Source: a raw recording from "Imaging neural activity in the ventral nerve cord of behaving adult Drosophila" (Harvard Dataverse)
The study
The authors open the dorsal thorax of adult flies to image the nerve cord and neck connective by two-photon microscopy while the tethered animal moves its legs on an air-supported ball.

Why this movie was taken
It is one whole trial (line DNa01, 23 May 2017, fly 4, 15:41) of many collected to assess the functional properties of DNa01, a pair of descending neurons projecting to the leg neuromeres. Behaviour is spontaneous apart from one air puff at 166.3 s. Left: x-z cross-section of the connective, cutting axons; cyan is GCaMP6s (calcium), red is tdTomato (activity-independent), white is both. Spots are not individually identified, may include other axons, and left/right is unrecorded. 0.145 µm/px horizontally; vertical is depth, scale unknown, with spots elongated by the optics. Cyan rising relative to red reports calcium; shifts or changes shared by both suggest tissue motion, which is not corrected. Right: infrared side view, yellow marking computed movement; black where video is missing (it covers 0.7-235.5 s). 325 frames, 0.727 s apart, each averaging two scans with one behaviour snapshot, so steps and walking direction are not resolved.

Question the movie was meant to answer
Does calcium in these axons change over the trial, and is any change related to the fly's movements?

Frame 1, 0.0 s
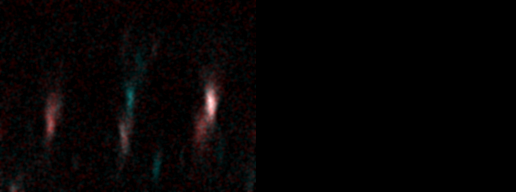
The neck connective carries the axons of descending neurons from the brain to the ventral nerve cord, where circuits in the leg neuromeres turn their spikes into leg movement. DNa01 is one such pair, with one axon expected on each side. Spikes open voltage-gated calcium channels, and the calcium that enters brightens GCaMP6s. That sensor reports over roughly a second, so it follows bouts of firing rather than single spikes or steps. The trial asks whether calcium in these axons rises when the tethered fly moves, spontaneously or after the puff.

At the start, the connective shows several axon profiles cut across: two strong lateral ones and a fainter group between them. The flanking arrangement makes the lateral pair plausible DNa01 candidates, but that is a guess. tdTomato dominates one lateral axon, suggesting modest GCaMP6s signal there. The opposite one carries strong signal from both markers, with a tdTomato-rich neighbour just deeper or shallower beside it. Some central profiles are nearly pure GCaMP6s, which could mean high calcium or simply little tdTomato expression. One frame cannot separate resting expression from activity, so these ratios serve as a starting reference. The fly's behaviour is not yet recorded.

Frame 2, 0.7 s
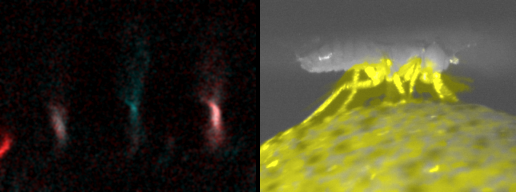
The fly is already active when the video begins: computed movement covers the legs and the ball surface beneath them, consistent with the legs driving the ball, though one snapshot cannot show the gait or when the bout started.

The connective moves too. All the axon profiles shift sideways and become bent or smeared, probably because the tissue moved during the depth scan as leg and body muscles strained the thorax. A tdTomato-rich structure also appears at the edge beside one lateral axon, more likely carried into the imaging plane than newly expressing.

Against that motion, the formerly tdTomato-dominated lateral axon is now nearly balanced between the two markers, as a calcium rise would produce. The opposite axon instead leans more toward tdTomato, so there is no shared increase across the pair. One-sided activity is possible, but sampling different parts of each axon could also alter these ratios; a sustained change would be more convincing.

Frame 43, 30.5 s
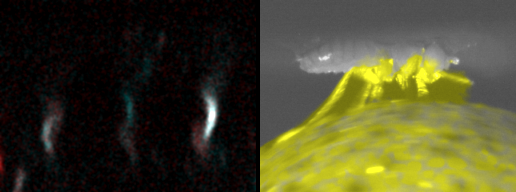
Calcium probably rises and falls separately in the two lateral axons, around a brief pause and then continuous walking. At 2.2 s the ball is still, the middle and hind legs are planted and only the forelegs and head region move, probably grooming; ball-driving resumes by 2.9 s. The axon that gained GCaMP6s signal at 0.7 s is already near balance in the pause and leans clearly toward GCaMP6s from about 4 to 11 s. The opposite axon becomes more tdTomato-dominated through the pause and stays low until about 11 s, then reaches near balance by 12-14 s, dips near 25 s, and is GCaMP6s-rich from 27 s to now. Meanwhile the first axon eases back to balance. The paler neighbour remains tdTomato-rich, so a general gain in sensor brightness is unlikely. This strengthens the case for one-sided activity raised at 0.7 s, most plausibly bouts of spiking.

From 2.9 s computed movement covers legs and ball throughout, so movement alone does not explain which axon is high. In other recordings the right-left difference in DNa01 firing follows turning [PMC12279373]; that would fit, but is a guess here because walking direction is unresolved. The profiles also bend, shift and double as the tissue moves, so changed sampling may contribute to smaller ratio changes.

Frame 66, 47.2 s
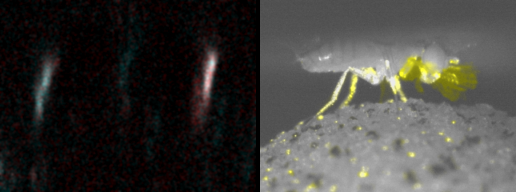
The fly stops driving the ball and shifts to movement confined to the front of its body, probably foreleg grooming. By 47.2 s the ball is nearly still and the middle and hind legs are planted, while computed movement surrounds the forelegs and the space ahead of the head. The axon profiles, repeatedly bent or doubled between 36 and 46.5 s, are now straight and single, as expected if walking had been shaking the connective.

Calcium in the axon that was GCaMP6s-rich at 30.5 s fell well before this stop. It leans slightly toward tdTomato from about 33 s, with legs and ball still moving, then fluctuates: lowest near 40 s, back to balance at 42-43 s, and tdTomato-leaning again by 47.2 s. Its first fall is therefore not simply the end of walking. The opposite axon becomes GCaMP6s-rich from about 32.7 to 36.4 s, drops abruptly to near balance at 37.1 s, and rises modestly again over the last two seconds before the stop. That exchange supports separate activity on the two sides. The remaining signal could be firing during grooming, slow sensor decay or a higher resting ratio; a longer pause would help separate these.

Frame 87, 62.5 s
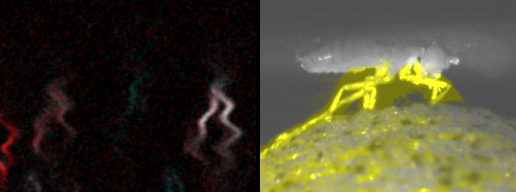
Both lateral axons fall to low calcium when the fly stands still, and calcium returns as it moves again. From 48.7 to 56.7 s all visible legs are planted with no computed movement. GCaMP6s relative to tdTomato roughly halves every three seconds in both axons, and by 52-57 s both are strongly tdTomato-dominated. The earlier signal was therefore not a high resting ratio; it more likely reflects firing that had just ended, with calcium clearance and sensor decay over seconds. A central profile stays GCaMP6s-rich, so the sensor's signal has not simply been lost everywhere.

After slight leg movements at 57.4 s, legs and ball move vigorously at 58.2 s, pause at 58.9 s and go again from 59.6 s. The axon with the paler neighbour has already risen by 58.2 s, keeps that rise in a straight profile at 58.9 s, and is balanced by 61.1 s, so bending cannot explain it. The opposite axon is still at its resting ratio at 58.9 s, comes closest to balance at 61.1 s and slips back by 62.5 s, when shaking bends and doubles the profiles. This is the clearest link to movement so far, but it cannot show whether firing precedes the legs.

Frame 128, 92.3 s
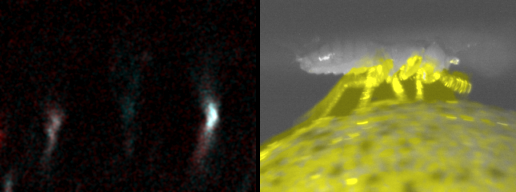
Calcium in the axon with the paler neighbour probably pulses and then stays high, while the fly drives the ball. This axon is GCaMP6s-rich from 64 to about 67.6 s and falls back to tdTomato-dominated at 72-73 s, just after the legs slow briefly at 71.2 s. It is then strongly GCaMP6s-rich from 77 s to now. Where tissue motion doubles its profile, both copies carry similar ratios, and the neighbour stays tdTomato-rich, so displacement alone is a poor explanation. Bursts of spiking merging into sustained firing would fit.

The opposite axon partly keeps its own course. It is strongly tdTomato-dominated until 67.6 s, while its partner is high, then comes near balance within about two seconds. It falls again with its partner at about 71-72 s, turns mixed by 78.5 s, leans clearly toward GCaMP6s at 84-88 s, and is slightly tdTomato-leaning now. The two axons are thus both raised for several seconds in the middle of this bout.

The dip after the slowing suggests that firing follows even short interruptions of walking, though one example is weak evidence. The one-sided period before 68 s came with legs and ball moving, so walking does not by itself recruit both sides.

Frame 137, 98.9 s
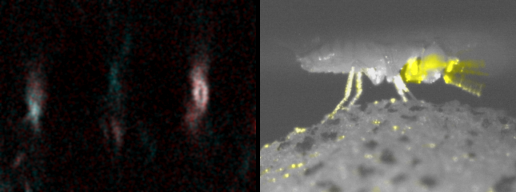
The fly stops driving the ball and turns to foreleg movement, probably grooming, as calcium in the two lateral axons briefly switches sides. The axon with the paler neighbour has already slipped from strongly GCaMP6s-rich to closer to balanced by 94.5-97.4 s while the legs still drive the ball, apart from a brief easing near 94.5 s. By 98.9 s it is tdTomato-dominated, the ball is still, the middle and hind legs are planted, and only the forelegs and head region move strongly. Reduced firing followed by calcium clearance would explain this fall.

The opposite axon shifts toward GCaMP6s from about 93-94.5 s, with some fluctuation, and peaks at 98.1 s just as the ball slows, while its partner falls. At 98.9 s it still leans toward GCaMP6s, but less. The opposite changes as the fly slows argue against a shared sensor or tissue effect; the later joint decline fits both axons losing drive at the stop.

The same pairing appeared at 47.2 s and, more weakly, in the pause at 2.2 s, so the opposite axon's signal may accompany foreleg movement. However, its rise begins during walking, so lingering calcium is an equally good explanation.

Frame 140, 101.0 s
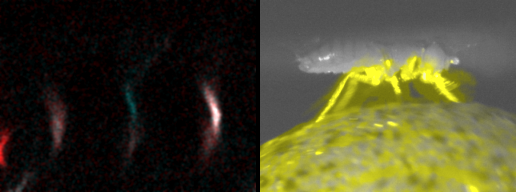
The fly resumes driving the ball, and calcium probably rises at once in the axon with the paler neighbour. During the pause this axon drains further, becoming most tdTomato-dominated at 100.3 s, when the forelegs are back near the ball and the other legs show slight movement. By 101.0 s legs and ball move vigorously and its core is nearly balanced between the markers, as a new burst of spiking would produce. The connective bends again and a tdTomato-rich structure enters at the edge, so changed sampling may contribute, but the neighbour stays tdTomato-rich. The same axon also led at 58-60 s, strengthening its link to the start of walking, although the opposite axon led after the 2.2 s pause and the order of firing and leg movement remains unresolved.

The opposite axon loses its GCaMP6s lean over about two seconds, starting while the forelegs still move, and is tdTomato-dominated now. This favours lingering calcium being cleared after earlier firing over activity tied to foreleg movement.

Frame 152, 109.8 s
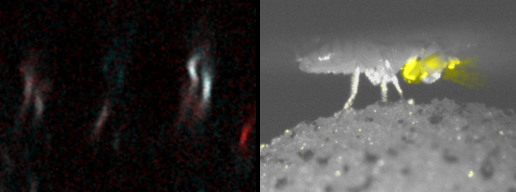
Renewed walking probably brings sustained firing in the axon with the paler neighbour, and its calcium outlasts the ball-driving. From near balance at 101.8 s it leans toward GCaMP6s by 102.5 s and, apart from small fluctuations, stays GCaMP6s-rich through 109.0 s, a rise within about two seconds of the restart that suits a spike train loading calcium. Its profile is fairly straight at 103.9-105.4 s and the neighbour stays tdTomato-rich, so tissue motion is a poor explanation.

The opposite axon responds later and more weakly: it becomes still more tdTomato-dominated until 103.9 s, then turns mixed from about 105 s, with bending making the small changes uncertain.

By 109.8 s the ball is still and only the forelegs and head region move strongly, probably grooming. The leading axon still leans toward GCaMP6s, unlike at 98.9 s, when the opposite axon did. Foreleg movement therefore has no fixed partner side, and lingering calcium from walking remains likely. The profiles are still doubled, so the connective was moving during this frame.

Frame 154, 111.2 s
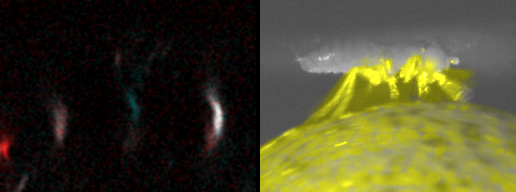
The fly goes from foreleg movement back to driving the ball within about 1.5 s, before either lateral axon shows a clear new rise in calcium. At 110.5 s the forelegs reach forward and the planted legs begin to move while the ball barely turns. By 111.2 s all visible legs move vigorously and the ball's texture streaks.

The axon with the paler neighbour loses its GCaMP6s lean by 110.5 s, as expected if calcium left from the earlier walk is being cleared. At 111.2 s it is near balance, perhaps recovering slightly, but this is too small to call a new burst. The opposite axon remains tdTomato-leaning. Firing may have only just resumed, with calcium and GCaMP6s still building up, so the next few seconds matter.

The axon profiles shift sideways together, and a tdTomato-rich structure enters beyond the opposite axon. The connective was therefore probably displaced as the fly changed posture, with no calcium change implied.

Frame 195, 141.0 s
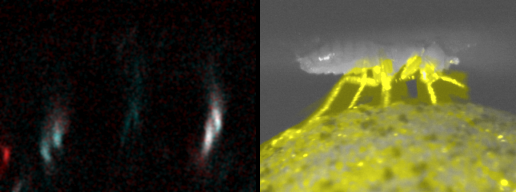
Walking resumes and calcium rises first in the axon with the paler neighbour, then the opposite axon joins and becomes the more GCaMP6s-rich while the legs keep working. The first axon, near balance at 111.2 s, is clearly GCaMP6s-rich from about 115 to 117.8 s and again from about 121 to 132 s, so the delayed rise considered at 111.2 s did occur. It drops briefly to near balance at 118.5-119.2 s, just after the fly hesitates at 117.8 s, much as it dipped after the slowing at 71.2 s. Its neighbour stays tdTomato-rich and the ratio is high even when the profile is straight at 126.5 s, which favours sustained spiking over tissue motion. It is nearly balanced now.

The opposite axon leans toward tdTomato until about 122 s, fluctuates around balance from 123 to 131 s, and is GCaMP6s-rich at 133-136 s and, after a dip near 138 s, again now, with both doubled copies sharing that lean. For several seconds both axons are raised before this one outlasts its partner. A similar exchange during ball-driving occurred around 33-36 s, supporting separate drive to each side, perhaps linked to turning.

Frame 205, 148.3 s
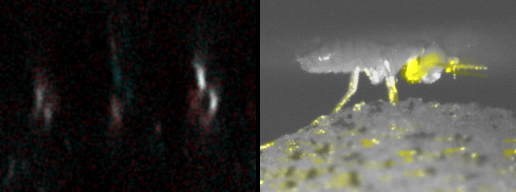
Calcium in the axon opposite the paler-neighbour one drops just after the fly hesitates and while its legs drive the ball again; the fly then switches to foreleg movement, probably grooming. At 145.4 s the ball slows and the forelegs are held close under the head for one sampled moment. This axon is still GCaMP6s-rich then, is near neutral at 146.1 s and leans toward tdTomato by 146.8 s, when legs and ball are moving vigorously again. Reduced firing followed by clearance of calcium over a second or two would explain the fall. It stays down through the last second and a half of ball-driving, so renewed walking does not bring this axon straight back.

The axon with the paler neighbour fluctuates around balance, with a slight GCaMP6s lean at 142.5 s, a small dip at 146.1 s and a slight lean again at 146.8-148.3 s, too small to call a new burst.

By 148.3 s the ball is nearly still, the visible middle and hind legs are planted, and a foreleg reaches ahead of the head. The opposite axon is only dimly neutral to tdTomato-leaning now, unlike at 47.2 and 98.9 s, which further weakens any link between it and foreleg movement. The doubled, shifted profiles show that the connective is still moving.

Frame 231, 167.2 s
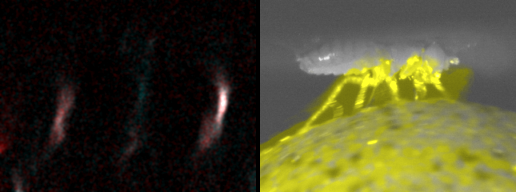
Both lateral axons settle to low calcium during a long stand, and in the first frame after the air puff calcium rises sharply in the axon with the paler neighbour. The forelegs still move at 149-149.8 s while both axons fall; from 150.5 s the legs are planted and the ball is still. Both axons are strongly tdTomato-dominated from about 155 to 165.8 s, as expected if firing stopped and calcium was cleared over a few seconds. The decline during foreleg movement suggests little firing accompanies it here. This repeats the 52-57 s rest, while a central profile stays GCaMP6s-rich throughout.

At 166.5 s, about 0.2 s after the puff, all visible legs and the ball already move vigorously. The leading axon is clearly paler in a nearly straight profile, while the opposite axon is still at its resting ratio. By 167.2 s the leading axon's core is nearly balanced, as a new burst of spiking would produce, and the opposite axon has begun to rise too, about one frame behind. The profile was straight at the first rise and the neighbour stays tdTomato-rich, so motion alone is a poor explanation. The same axon led at 58-60 s without a puff, so its firing may accompany movement onset, although a direct sensory response to the puff remains possible.

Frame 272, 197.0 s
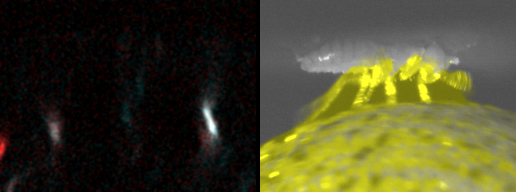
The bout that follows the puff brings calcium into both lateral axons, after which their activity separates while the fly keeps driving the ball. The opposite axon, one frame behind at 167.2 s, catches up quickly: it is GCaMP6s-rich by 168.7-169.4 s and stays so past 175 s, while the axon with the paler neighbour leans toward GCaMP6s from about 170 s. This joint rise suggests firing on both sides early in the bout, despite the staggered start.

The opposite axon then becomes mixed by 181.7 s. At 183-185 s the fly hesitates, with the forelegs held close under the head. The leading axon, high until 183.2 s, dips toward tdTomato at 185.4 s, and the opposite axon is tdTomato-dominated at 185-187 s. A shared loss of drive at the hesitation, followed by calcium clearance, would fit, as after the slowing at 71.2 s. Both recover partly by 189-192 s; the opposite axon slips back to near neutral or tdTomato-leaning now, while the leading one is GCaMP6s-rich again in a straight profile. Its neighbour stays tdTomato-rich, favouring renewed spiking over motion.

Calcium therefore accompanies active bouts and dips around interruptions; what separates the two sides during walking, perhaps turning, remains a guess.

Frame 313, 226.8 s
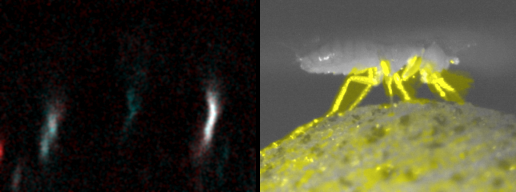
Calcium in the two lateral axons probably dips as the fly hesitates repeatedly, then rises together before the sides begin to separate again. Walking is interrupted for about a frame at 202.8 and 206.5 s and again near 211 and 213 s. The axon with the paler neighbour, GCaMP6s-rich at 202.1 s, dips at 203.6 s, at 207-208 s and at 211.6 s, in each case within about 1.5 s of a slowing. The opposite axon also leans toward tdTomato at 207-209 s. The connective shifts sideways at 207.2 s, but the dip persists at 207.9 s when it is back in place, so changed sampling is not the whole explanation. Brief losses of descending drive with each interruption would fit.

The axons are mixed at 212.2 s, and both are GCaMP6s-rich from 216.6 to 221.7 s, during uninterrupted ball-driving. The neighbour remains tdTomato-rich and the doubled copies at 221.7 s share the lean, favouring renewed spiking on both sides. This is a second clear joint rise of the kind seen at 172.3 s, so activity is not strictly alternating.

After another hesitation at 223.2 s the neighbour-side axon eases to near balance by 224.6-226.8 s, while the opposite axon, after a brief dip, keeps its GCaMP6s lean. Ball texture is on average somewhat more streaked during the joint rise, so faster walking may recruit both axons, but snapshots make this weak.

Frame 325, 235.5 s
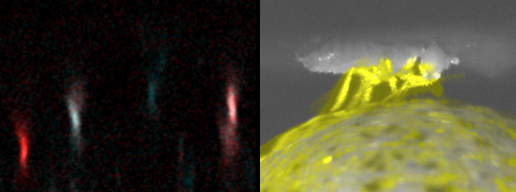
Calcium in the axon with the paler neighbour rises briefly and then drains as the fly slows, while the opposite axon follows a different course. The first axon climbs from near balance to GCaMP6s-rich by 229-231.9 s, during vigorous leg movement. It turns tdTomato-leaning at 232.6 s, when the forelegs are bent beneath the head, and is tdTomato-dominated at 234.0 s, when the ball is almost still. A drop in firing followed by clearance over about three seconds would explain this.

The opposite axon loses its GCaMP6s lean by 229.0 s, while legs and ball move, and regains it by 231.9-232.6 s, just as its partner falls. Its core still leans toward GCaMP6s now, so a shared sensor change is unlikely.

Legs and ball move vigorously again from 234.8 s, with the forelegs still held up, and the first axon is at its lowest in that frame. At 235.5 s it is only slightly paler, still tdTomato-dominated. Unlike at 58-60, 101.0 and 166.5 s, it shows no sharp early rise, and here the opposite axon carries the signal; firing may be delayed or weak. The tdTomato-rich structure entering beyond the opposite axon reflects connective displacement. Behavioural video ends here, so later calcium cannot be matched to movement.

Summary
Descending axons in the neck connective carry spikes from the brain to leg circuits. Spikes admit calcium, which brightens GCaMP6s against tdTomato over seconds. Two lateral axons, plausibly the DNa01 pair, changed this ratio repeatedly. Both drained to low calcium during the two long stands (48.7-56.7 and 150.5-165.8 s), the ratio halving about every three seconds. Calcium in the axon with the paler neighbour rose as vigorous movement began at 58.2, 101.0 and 166.5 s, the last in the first frame after the puff. It stayed high from 77 to 92.3 s and for most of 115-132 s, probably through sustained firing.

The opposite axon often followed its own course: it led after a short pause at 2.2 s, took over near 33-36 and 140-145 s, and stayed low at 64-67.6 s while its partner was high. Both were high together at 84-88, about 170-175 and 216.6-221.7 s. When the fly switched to probable foreleg grooming (2.2, 47.2, 98.9, 109.8, 148.3 s), signals were mixed or fading. Movement also displaced and bent the axon profiles, but the neighbour stayed tdTomato-rich and changed far less than the axon beside it.

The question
The movie answers partly. Calcium very probably changes: the same axon goes from strongly tdTomato-dominated at rest to near balance within two or three seconds of movement, first in straight profiles at 58.9 and 166.5 s, and becomes GCaMP6s-rich during later walking. It is related to movement. Both axons are low in the two long stands, and the neighbour-side axon also dips slightly within about 1.5 s of brief hesitations during walking (for example at 71.2, 117.8, 183-185, 202.8 and 206.5 s); the opposite axon does so less consistently. Three puff-free trials of the same fly also show both axons low at rest and rising with movement. In other work DNa01 was seen to be hyperpolarized when a walking fly briefly stopped, and DNa02, a related neuron, began firing about 0.25 s before movement [PMC12279373]; this movie is too slow to show such an order. What the movement does not explain is which axon is high: either can be low for seconds while legs and ball move. Few stands, one puff, uncorrected motion, clipped peaks in the brighter axon and unresolved steps leave cause and walking direction open, and the axons' DNa01 identity is unconfirmed.

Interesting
First, the two sides exchange activity during walking yet sometimes rise together. In other recordings the right-left difference in DNa01 firing follows turning [PMC12279373], so combined turning and walking drive would fit. I am fairly confident of the separate changes, but turning is a guess here. Motion-corrected ratios from identified axons, with ball rotation measured on all axes, would test it; unilateral activation could test cause.

Second, foreleg movement has no fixed partner side: the opposite axon leaned toward GCaMP6s at 98.9 s, the neighbour-side axon at 109.8 s, and both fell while the forelegs moved at 149-149.8 s. Lingering calcium from walking may explain this, with little firing during grooming. Confidence is moderate. Longer grooming bouts with a faster sensor or electrophysiology would separate these.

Third, the neighbour-side axon led three movement onsets, including the puff response, but the opposite axon led after 2.2 s. At 111.2 s calcium had hardly drained, and at 235.5 s no sharp rise followed. In puff-free trials of the same fly the opposite axon led some starts by one to two seconds. The leading side therefore probably varies with the kind of start, such as its direction, rather than belonging to one axon. Confidence is low to moderate. Repeated puffs from each side, with spontaneous starts and puffs during leg immobilization, could distinguish motor from sensory drive.

